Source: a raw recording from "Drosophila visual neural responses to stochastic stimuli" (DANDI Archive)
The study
The authors change ion channel expression in single neuron types of the fly's motion-detection circuit and ask how the timing of excitatory and inhibitory inputs sets the speed tuning of motion detection. Mi1 neurons are excitatory medulla inputs to the direction-selective T4 cells.

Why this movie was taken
It is one recording of many, made to measure visual responses of Mi1 in control and manipulated flies; nobody chose it for what it shows. A living female Drosophila melanogaster has RNAi against the sodium channel para in Mi1. One panel shows two-photon fluorescence (930 nm excitation) of GCaMP6f in Mi1 in the optic lobe, brighter as calcium rises. The clip is an excerpt (raw frames 7603-8382 of 11577) lasting 0 to 59.69 s, with 195 frames about 0.31 s apart, each averaging 4 raw frames. Times assume 13 Hz; the series header says 3 Hz, taken to be an error. Visual stimuli were used in the session, but what was shown during this clip is not stored. Horizontal stripes or uniform flicker are probably stray stimulus light. Stored frames appear motion-corrected, so black margins or jumps may occur. Contrast is fixed; bleaching is uncorrected; scale is not recorded; orientation may be rotated or mirrored.

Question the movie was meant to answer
Does calcium in these Mi1 neurons change during the recording, and if so where and with what time course?

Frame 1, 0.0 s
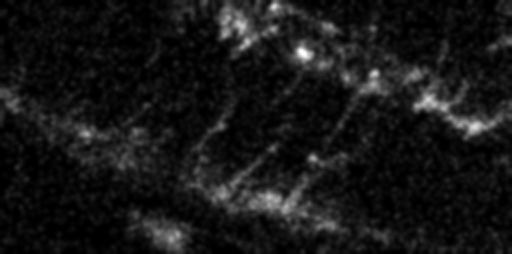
The Mi1 neurons are columnar cells of the fly medulla, normally one per visual column, so neighbouring neurites run in parallel and each column reports one point in visual space. In other work, each Mi1 receives glutamatergic input from L1 that rises in the dark and falls in the light. The sign is inverted through glutamate-gated chloride channels, with GABAergic inhibition also contributing, so Mi1 is excited by brightening (PMC6845231). It then releases acetylcholine onto T4 dendrites in layer M10. Its arbors lie mainly in layers M1, M5 and M9-10.

Here, thin parallel neurites link two bands of brighter, knobbly arbors, and a few fine processes continue beyond one band. These bands are probably two of the Mi1 layers, but I cannot say which, since orientation and scale are unknown. The neurites look broken, probably because they leave the optical plane.

Para carries the voltage-gated sodium current. Knocking it down in Mi1 tests whether that current boosts or speeds signals travelling from distal input to proximal output, and so shapes the timing of excitation to T4. GCaMP6f reports only the slower calcium consequence.

At this moment GCaMP6f is brightest in scattered arbor swellings and dim in the connecting neurites. That may reflect calcium, but also indicator amount and membrane packed into the plane, so one frame cannot distinguish rest from activity.

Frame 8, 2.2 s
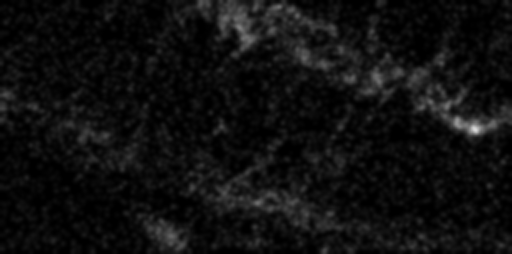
Calcium in these Mi1 neurons appears to sag and partly recover in both layers, then fall across the population. The arbor swelling that is brightest at the start loses about half its GCaMP6f signal by 0.9 s, regains some by 1.2-1.5 s, and is down to about a third of its starting level at 2.2 s. The other arbors share this timing, including the curved arbor at the far end of the brighter band and the swellings of the other band. They differ in size: a neighbouring arbor rises at 1.2 s above its starting level, together with the neurite leaving it, while the first swelling never regains its own. A common drive reaching the columns at different strengths could do this, and the swelling's early brightness was not just packed indicator.

By 2.2 s both bands and most neurites have dimmed, while the curved arbor keeps more signal. Renewed inhibition from the L1 pathway as light dropped could do this, with GCaMP6f clearing over a few hundred milliseconds, but so could a small shift in focus. If it is calcium, para knockdown has not silenced these cells. Sampling is too coarse to show which arbor leads.

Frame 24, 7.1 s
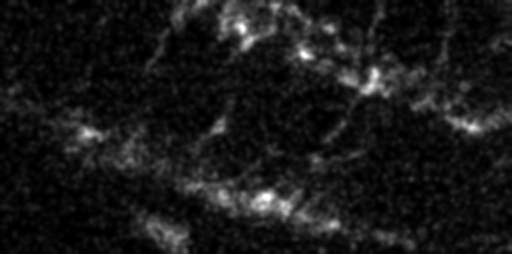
Calcium in the Mi1 population stays low for about 4 s and then rises together across many columns. From 3.1 to 6.5 s the arbors flicker only weakly, and the band away from the curved arbor almost vanishes. The rise is first clear at 6.8 s, and by 7.1 s GCaMP6f is bright in swellings along both bands and in several linking neurites, including a varicosity barely visible before.

A shared rise within about 0.6 s suggests a common drive, probably brightening that relieves inhibition from the L1 pathway over many columns, although the stimulus is unknown. The spaces between neurites stay dark, which argues against stray light. A focus shift may contribute, because different neurite segments come into view, but it would less easily brighten both bands so strongly. The curved arbor about doubles while the largest cluster of the other band rises some six- to sevenfold, so the drive, the resting calcium or the indicator level may differ between them. The isolated patch beyond the weaker band also doubles; if it is labelled tissue, it probably responds too.

If this is calcium, para knockdown leaves signals in both layers, perhaps through graded spread or residual channels. The sampling cannot show which layer leads.

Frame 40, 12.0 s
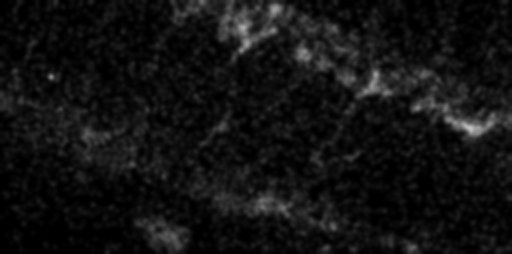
Mi1 calcium stays raised for about 3.5 s after the shared rise, with a sag and recovery on the way, then falls in steps. A single GCaMP6f transient would clear sooner, so sustained or repeated input probably kept it up. The band away from the curved arbor stays bright through 8.6 s, falls by nearly half by 9.2 s, and regains most of its earlier peak at 10.2 s. The other band sags less, but its branched swelling with a long linking neurite reaches its highest level at 10.2 s. By 11.1 s the far band has dropped to about half, while swellings in the other band are still bright. A final step between 11.7 and 12.3 s is then shared by both.

Returning inhibition could end the drive, with the far layer adapting sooner. In other work, Mi1 calcium in M9-10 responds to a 5 s flash with a peak that decays to a plateau (PMC6845231), which could look like this without any para effect. Weaker spread along para-depleted neurites is possible too, but without a control this remains a guess. A tilt in focus could also dim one band first, especially as its swellings lose definition.

The curved arbor climbs to about 1.5 times its 8.0 s level by 9.2-10.5 s and outlasts its neighbours; its column may have a different input.

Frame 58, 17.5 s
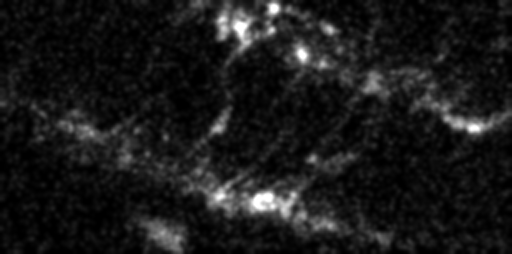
Mi1 calcium stays low for about 4 s, then surges again in both layers. From 12.9 to 15.7 s the arbors of both bands sink close to background. GCaMP6f recovers slightly by 16.6 s, steps up in both bands at 16.9 s, and by 17.5 s swellings in both bands, several linking neurites and the same varicosity are bright. The low phase and abrupt rise repeat the earlier cycle, with onsets roughly 10 s apart. The drive may therefore be a recurring light step that relieves inhibition from the L1 pathway, though two rises do not establish a rhythm.

The largest cluster in the band away from the curved arbor rises about fourfold between 16.6 and 17.5 s, while the curved arbor and the isolated patch beyond that band about double. Such unequal gains argue against a change in laser or detector gain, and suggest that the patch carries a calcium signal of its own. The curved arbor completes its rise within one sample at 16.9 s, before most others, so its column probably shares the drive above a higher baseline. Focus may still contribute, since neurites sharpen at the peak. Para-depleted Mi1 neurons can evidently produce repeated calcium rises in both layers; whether these are weakened needs controls.

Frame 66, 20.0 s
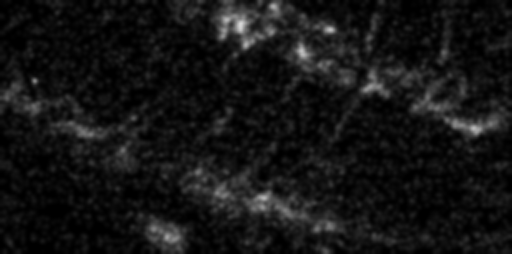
Mi1 calcium holds a plateau across both layers, then drops steeply in both at nearly the same time, though not to its quiet level. From 17.5 to 19.1 s the arbor swellings and the varicosity stay bright, so the drive is probably sustained or repeated. By 19.7 s GCaMP6f has lost more than half its signal in the largest cluster away from the curved arbor, and about half in the brightest swelling of the other band. At 20.0 s the arbors average roughly half their plateau, still about twice the low level before this rise. That speed fits the indicator clearing after input weakens, perhaps as darkening briefly restores inhibition.

The isolated patch falls too, by about 40%, so it cannot exclude a gain change, although arbors falling by different fractions make that unlikely. Between 19.7 and 20.0 s neurites beyond the other band become clearer while linking neurites fade, so a focus shift probably contributes to the last part of the fall.

The two layers sag together here, whereas the far layer fell first in the previous episode. The earlier lag is therefore poor evidence for weakened spread along para-depleted neurites.

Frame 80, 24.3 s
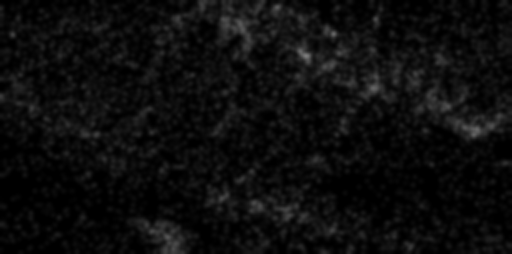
Mi1 calcium recovers from its dip, peaks again in both layers, then falls to a low level. Recovery begins at 20.3 s, when GCaMP6f gain is clearest in swellings of the band with the curved arbor. By 21.2-21.5 s both bands, several linking neurites and the varicosity are bright again. The near layer's brightest swelling regains its early peak, but the largest far-layer cluster reaches only about half of its own, so the far layer may adapt more within the episode. Most arbors drop sharply by 22.2 s. The stretch beside the curved arbor follows only about one sample later, probably because those columns lose their drive slightly later or clear calcium more slowly.

The previous episode also sagged and recovered before ending, and final falls near 2, 12 and 22 s suggest a stimulus sequence repeating about every 10 s. Brief darkening within the bright phase, or inhibition recruited by the response itself, could produce the mid-episode dip.

The isolated patch declines with the arbors to its own low level, so it is not a steady reference. By 24.3 s it changes shape and dims along with the curved arbor, so focus probably contributes to that last step.

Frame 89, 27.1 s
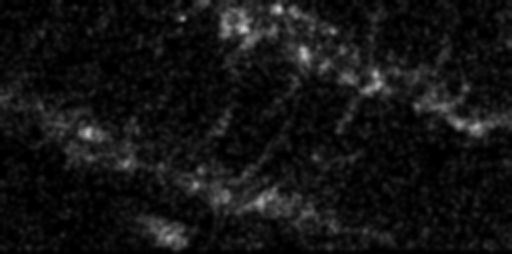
Mi1 calcium begins a third rise across both layers, after about 4 s at a low level. From 24.6 to 26.5 s the arbors only flicker weakly. GCaMP6f steps up at 26.8 s, and by 27.1 s swellings along both bands stand at about twice their quiet level, with several linking neurites visible. The far band gains at least as much in proportion as the other, and the curved arbor gains less, from a higher baseline.

Onsets near 7, 17 and 27 s now support a 10 s cycle, roughly 5 s active and 5 s quiet. Such regularity points to a stimulus schedule more than spontaneous activity. The sags within episodes suggest fluctuating light during each active half, with inhibition repeatedly lifted and restored, but this is a guess.

The isolated patch gains about 40%, much like the curved arbor, so it cannot serve as a gain reference; unequal gains between columns are the better argument that calcium is changing. Sharper neurites suggest some focus change. Para-depleted Mi1 neurons show no obvious loss of response over three cycles; normal amplitude or speed cannot be judged here.

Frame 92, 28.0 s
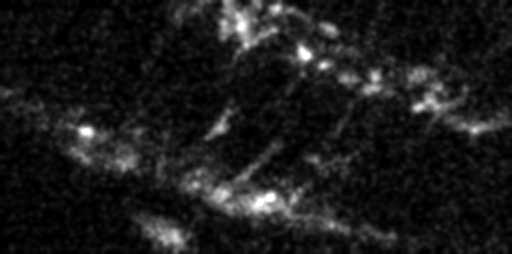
Mi1 calcium is still climbing into the third episode, and columns approach their peaks differently. In the band with the curved arbor, many swellings gain GCaMP6f signal within one sample, by 27.4 s. The stretch beside the curved arbor lags, then jumps by about two thirds at 28.0 s. The other band also brightens by 27.4 s, and its largest swelling cluster keeps gaining through 28.0 s. The varicosity between the layers doubles with the first step and rises a little more.

The climb over about 0.9 s suggests sustained or repeated drive, with some columns joining later. Different visual input, calcium entry, buffering or removal could explain this, as could slower spread along para-depleted neurites. Because late gains occur in both layers, they do not favour slow spread from one to the other.

The curved arbor changes much less, and this unequal change argues against a gain shift. The isolated patch brightens steadily, by about two thirds, in step with the far layer, so it probably responds as well. One linking neurite fades over part of its length while the rest sharpens, so a focus shift probably adds to the late gain.

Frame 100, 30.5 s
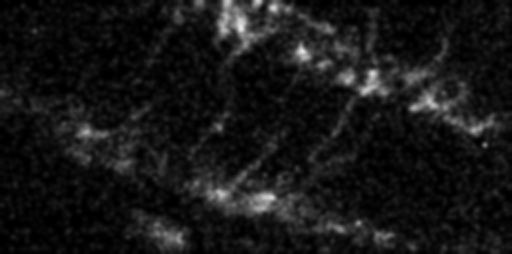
Mi1 calcium holds a plateau, then eases down in both layers with a shared dip. The largest far-layer cluster keeps strong GCaMP6f signal through 29.2 s, drops to about two thirds by 29.8 s, partly recovers at 30.2 s and is lower again at 30.5 s. Near-layer swellings follow the same sequence, with somewhat shallower dips. The stretch beside the curved arbor peaks at 28.9-29.2 s and has lost about a third by 30.5 s. The linking varicosity fades earlier, from 28.3 s, with one brief return.

The earlier episodes sagged near 9.2 and 19.7-20.0 s, also about 2 to 3 s after onset. This dip, though shallower than the second, therefore hints that the light sequence has a brief mid-episode decrement, or that the circuit itself recruits delayed inhibition. Both layers take part, so it gives no sign that signals fail to spread along para-depleted neurites.

Focus is a serious alternative for individual structures: other linking neurites and a ring-like arbor become clearer by 30.5 s as the varicosity shrinks. The isolated patch also dims somewhat, as the arbors do, so it does not rule out a non-calcium contribution.

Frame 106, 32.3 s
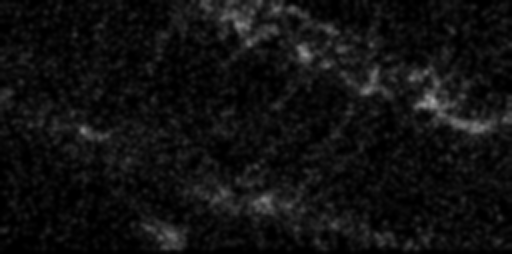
Mi1 calcium holds up until 31.7 s, then collapses in both layers within about 0.6 s, ending the third episode roughly 5 s after its onset. This fits the 10 s cycle, and the fall is fast enough for GCaMP6f clearance after the drive stops, probably as darkening restores inhibition. At 32.0 s the swellings have already dimmed while several linking neurites remain as distinct as before, which argues against defocus for the first step. The neurites fade by 32.3 s.

Before the collapse, near-layer swellings reach a second peak at 31.4-31.7 s, as they did late in the second episode. The stretch beside the curved arbor gains most, nearly doubling from its 30.8 s low. The largest far-layer cluster holds steady instead, at about two thirds of its early peak, so the far layer again gives less in the second half of the episode.

Both layers and that stretch then fall together, giving no sign of slowed spread along para-depleted neurites, though finer delays would be missed. The isolated patch also returns to its quiet level, so it follows the cycle rather than providing a fixed reference.

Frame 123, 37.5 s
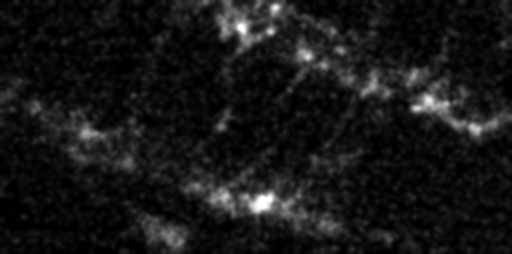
Mi1 calcium stays low for about 4 s, then surges in both layers for a fourth time, with onset at 36.9 s. That matches the schedule of rises near 7, 17 and 27 s, so a repeating stimulus is now the likeliest driver, probably a bright phase that relieves inhibition from the L1 pathway. By 37.5 s GCaMP6f is strongest in the largest swelling cluster away from the curved arbor, which has roughly tripled. The stretch beside the curved arbor brightens as sharply, and slightly ahead of its neighbours, unlike its late rise in the third episode. The isolated patch rises by about half; these unequal gains argue against a change in detector gain.

The quiet phase is nearly flat, at the same level as earlier quiet phases. That cluster and the varicosity drift up only slightly just before the rise, which is too little to separate relaxing inhibition from noise or small focus changes. The steady floor means there is no obvious bleaching or build-up of resting calcium so far. Para-depleted Mi1 neurons still show no obvious failure with repetition.

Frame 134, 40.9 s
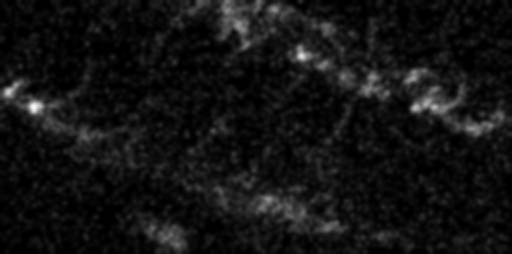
Mi1 calcium dips early in the fourth episode in the far layer only, recovers to a strong peak, then falls in most arbors of both layers. The largest cluster away from the curved arbor loses about a quarter of its GCaMP6f signal by 38.2 s and exceeds its earlier level by 38.8 s, when several linking neurites and the varicosity also brighten. The near layer holds or rises meanwhile, so this dip is not a loss of drive to whole columns; local inhibition or a tilt in focus could cause it. The cluster then eases down through 40.3 s, before both bands drop at 40.6-40.9 s.

That drop comes about 3.5 s after onset and leaves most arbors well above their quiet level, so it may be a mid-episode dip like the one at 20.0 s. As the rest dims, two swellings at the far end of the weaker band brighten sharply. Their columns may receive different input, but fine processes also become clear beside them, so tissue movement into focus is at least as likely. Such opposite changes make a loss of laser power unlikely. They offer no clear evidence about para.

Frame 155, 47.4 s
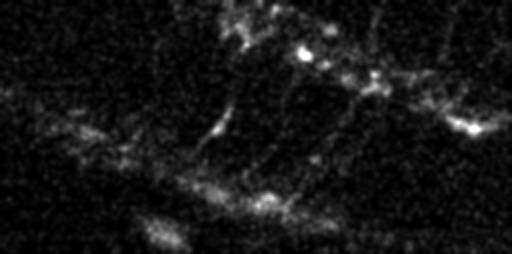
Mi1 calcium briefly recovers in both layers before its fourth episode ends, stays low for about 4 s, then rises a fifth time on the 10 s schedule. GCaMP6f climbs back at 41.2-41.5 s in near-layer swellings, the curved arbor and, more weakly, the far layer, so the fall at 40.9 s was a mid-episode dip. As in the second and third episodes, the far layer regains only about half of its early peak. Both layers then fall together between 41.5 and 42.5 s. The stretch beside the curved arbor, bright until 41.8 s, lags by one sample at most.

The new rise begins at 47.1 s. At 47.4 s that stretch has only doubled from its quiet level, while the curved arbor is already one of the brightest structures. Those columns may receive later input, as a patterned stimulus could produce, although they rose promptly in the fourth episode.

The two end swellings dim by 41.8 s while the fine process beside them remains visible, which favours a brief calcium rise over movement. The isolated patch also brightens at 47.4 s, and linking neurites sharpen, so focus may inflate this peak. Repeated rises persist despite para knockdown.

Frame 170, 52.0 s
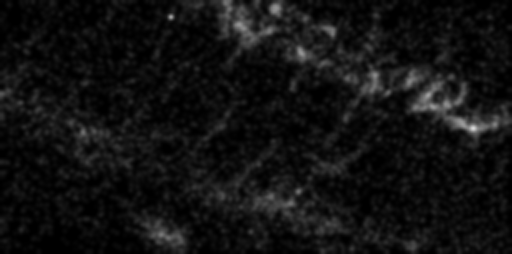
Mi1 calcium completes its fifth rise by 48.0 s, sags twice with recoveries between, peaks once more at 51.4 s and then falls in both layers. The lagging stretch beside the curved arbor more than doubles within 0.6 s of 47.4 s, so its columns follow with only a short delay, perhaps from later visual input. GCaMP6f dips at 48.6-48.9 s, recovers at 49.5 s, and drops again by 50.5-50.8 s, most steeply in the far layer.

At 51.4 s both layers rebound together for about one sample. Most near-layer swellings come close to their early peak, but the largest far-layer cluster reaches only about two thirds of its own. Both then fall within about 0.6 s. A late peak shortly before the end also closed the second, third and fourth episodes, so it is probably part of the stimulus sequence. The smaller far-layer rebound suggests stronger adaptation or weaker drive there, but an effect of para loss cannot be tested without a control.

The linking varicosity fades between 48.9 and 49.8 s while a neighbouring neurite sharpens, so focus probably contributes there. The isolated patch rises about threefold and declines through this episode, so it probably carries calcium signal; a ring-like arbor becoming clear by 52.0 s again suggests movement.

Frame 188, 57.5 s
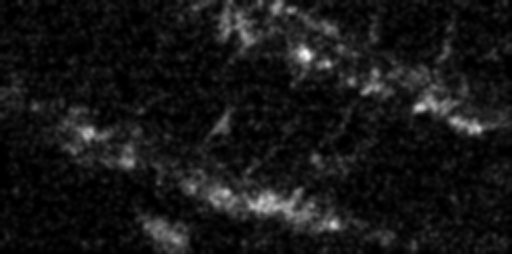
Mi1 calcium finishes its fifth episode, stays low for about 3.5 s, then rises for a sixth time in both layers between 56.6 and 57.5 s. The last remnant fades by about 52.6 s in the far layer and 53.2 s in the near layer, chiefly because the stretch beside the curved arbor and the curved arbor itself tail off more slowly. Slower calcium removal or longer drive there could explain this.

At the new rise, the far layer gains most in proportion, and the linking varicosity returns sharply. Onsets now recur near 7, 17, 27, 37, 47 and 57 s, making a repeating stimulus, probably brightening that lifts inhibition from the L1 pathway, much likelier than spontaneous activity.

The stretch beside the curved arbor has more than doubled by 57.5 s, but reaches only about half of its fifth-episode peak, so it is too early to say whether its delay is repeated. The isolated patch nearly doubles, while the far cluster gains almost fourfold; unequal changes again argue against gain, though focus may sharpen the varicosity. Para-depleted Mi1 neurons show no obvious run-down within this minute, but without controls their strength and speed cannot be judged.

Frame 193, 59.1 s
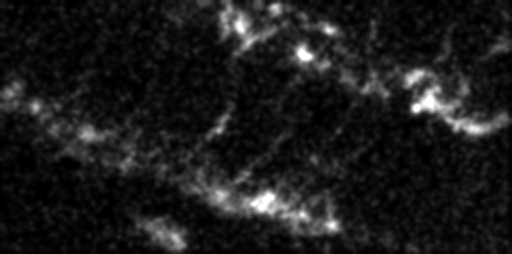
Mi1 calcium keeps building through the sixth episode, but unevenly across columns. The stretch beside the curved arbor dims at 57.8 s, then climbs from 58.5 s to a high level at 58.8–59.1 s, about 1.5 s after the rise was first clear. The brightest swelling farther along the same band had reached most of its level by 57.5 s. The stretch also brightened late in the third and fifth episodes, so its columns may receive a later visual input, or a brief return of inhibition followed by renewed drive. It is now about three times brighter than at its peak in the first episode, although its quiet level has not changed, so the response of these columns, or their overlap with the optical plane, has grown.

The largest far-layer cluster also reaches its strongest GCaMP6f signal by 59.1 s, the swellings at the end of that layer about double, and those between them hold steady. This suggests columns following different inputs, although the varicosity narrowing into a neurite and a fine process appearing near the curved arbor suggest some focus change. The isolated patch peaks at 58.5 s and then eases, so it follows its own course.

Para-depleted Mi1 neurons still reach strong calcium levels in both layers during the sixth episode; normal strength and timing need controls.

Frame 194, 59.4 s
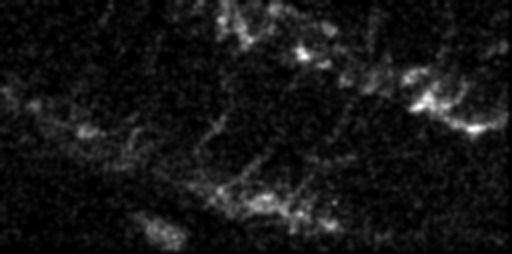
Mi1 calcium may drop from its peak, as GCaMP6f falls in every structure within one 0.3 s sample and most steeply in the far layer. The largest cluster there loses about 40% of its signal, as do several other swellings of that layer. The near layer loses less: the stretch beside the curved arbor and the curved arbor itself fall by a little over a fifth and stay bright. The drop comes roughly 2 s after onset, close to the timing of the sags near 9.2, 19.7 and 29.8 s, so it may be the same brief mid-episode return of inhibition. The larger loss in the far layer also fits several earlier sags.

Focus probably exaggerates this step, because two linking neurites now run more clearly toward the far layer while the varicosity fades. The isolated patch falls too, by about a quarter, so a brief loss of excitation or a tissue movement affecting the whole plane cannot be excluded. One sample cannot separate a dip from the episode's end, nor show whether para knockdown weakens calcium in the far layer.

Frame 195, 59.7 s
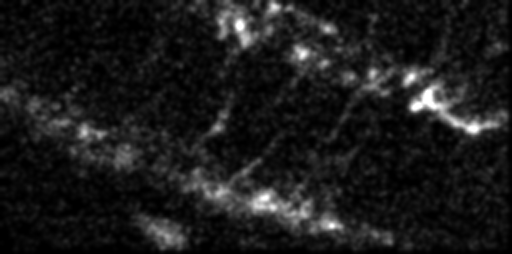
Mi1 calcium remains high in both layers, so the sixth episode had not ended. The largest far-layer cluster regains much of its GCaMP6f signal within one sample, swellings farther along that layer brighten, and the curved arbor strengthens along its length. The 59.4 s dip therefore lasted a single sample in all these structures. The varicosity returns as linking neurites change in clarity, so tissue moving out of and back into focus probably explains much of it. A very brief return of inhibition could add to it, but loss and recovery within about 0.6 s are hard to resolve with GCaMP6f at this sampling. The isolated patch recovers part of its loss as well, which fits a disturbance of the whole plane.

Over the minute, these para-depleted Mi1 neurons show six calcium rises in both layers, about 10 s apart, probably following a repeating stimulus. Quiet levels stay nearly constant throughout, so bleaching or run-down is not evident. Column and layer differences are partly confounded by focus, and any effect of para on strength or speed needs controls.

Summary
Mi1 neurons are columnar medulla cells. In other work, brightening lowers glutamatergic L1 input and, with help from GABAergic inhibition, Mi1 is excited (PMC6845231); it then excites T4. Here, parallel neurites link two arbor bands, probably two medulla layers. Fine processes continue past the near band (with the curved arbor) but apparently not past the far one, which would suit M5 and M9-10. GCaMP6f falls at about 2 s, then rises in both bands near 7, 17, 27, 37, 47 and 57 s, about two- to sixfold. Each completed episode lasts 4.5-5 s, sags and recovers on the way, and ends near 12, 22, 32, 42 and 52 s with both layers falling within about 0.2 s of each other. Within episodes the far layer declines more than the near layer. The regular cycle, about 5 s active and 5 s quiet, suggests a repeating stimulus, perhaps long light flashes, but the stimulus is unknown. The linking varicosity and the isolated patch rise and fall with the arbors, so the patch is no reference for gain; unequal changes between columns and steady quiet levels argue better for calcium. Para-depleted Mi1 neurons therefore very probably still carry repeated calcium signals in both layers, with no obvious run-down. Focus changes distort individual steps.

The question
Yes, calcium very probably changes, but the movie answers only partly. It is clear on the coarse pattern: six rises about 10 s apart, in both layers and many columns. The pairs 6.5 and 7.1 s, 16.6 and 17.5 s, and 31.7 and 32.3 s show it best. Between episodes arbors return to nearly the same low level each time. Exact amplitudes, layer order at onset and column delays remain uncertain, because neurites enter and leave focus and samples are 0.31 s apart. Times also depend on the assumed 13 Hz. Without stimulus records or a control under the same stimulus, neither the cause nor any para effect can be established.

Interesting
First, the far layer relaxes during every completed episode: in its second half the largest cluster averages about 35-70% of its early rise, while most near-layer swellings keep more, yet both layers end together. Mi1 output arbors in M9-10 decay from a peak to a plateau during 5 s flashes in other work (PMC6845231), so this may be ordinary adaptation. Confidence is moderate for the pattern and low for the cause; imaging both layers under identical flashes in control and para-RNAi flies, with a calcium-insensitive reference, could test it.

Second, the stretch beside the curved arbor changes across the minute. Its peaks grow from about twofold to five- or sixfold above a constant quiet level, while the branched swelling next along the band falls from about fivefold to twofold. The stretch also rises 0.3-0.8 s late in the third, fifth and sixth episodes but promptly in the fourth, and ends with the others. Stimulus position may shift between columns, or slow drift may change which arbors lie in focus. Confidence is low to moderate; receptive-field mapping and volumetric imaging would separate these.

Third, the episodes share an internal shape: a sag 2-4 s after onset, then a second peak about 3-4 s after onset (10.2, 21.2, 31.4, 41.5 and 51.4 s), usually weaker in the far layer. The light sequence may contain a brief decrement, or delayed inhibition in the circuit may produce it. Confidence is moderate for the pattern; stimulus records, or steady flashes of known length, would decide.

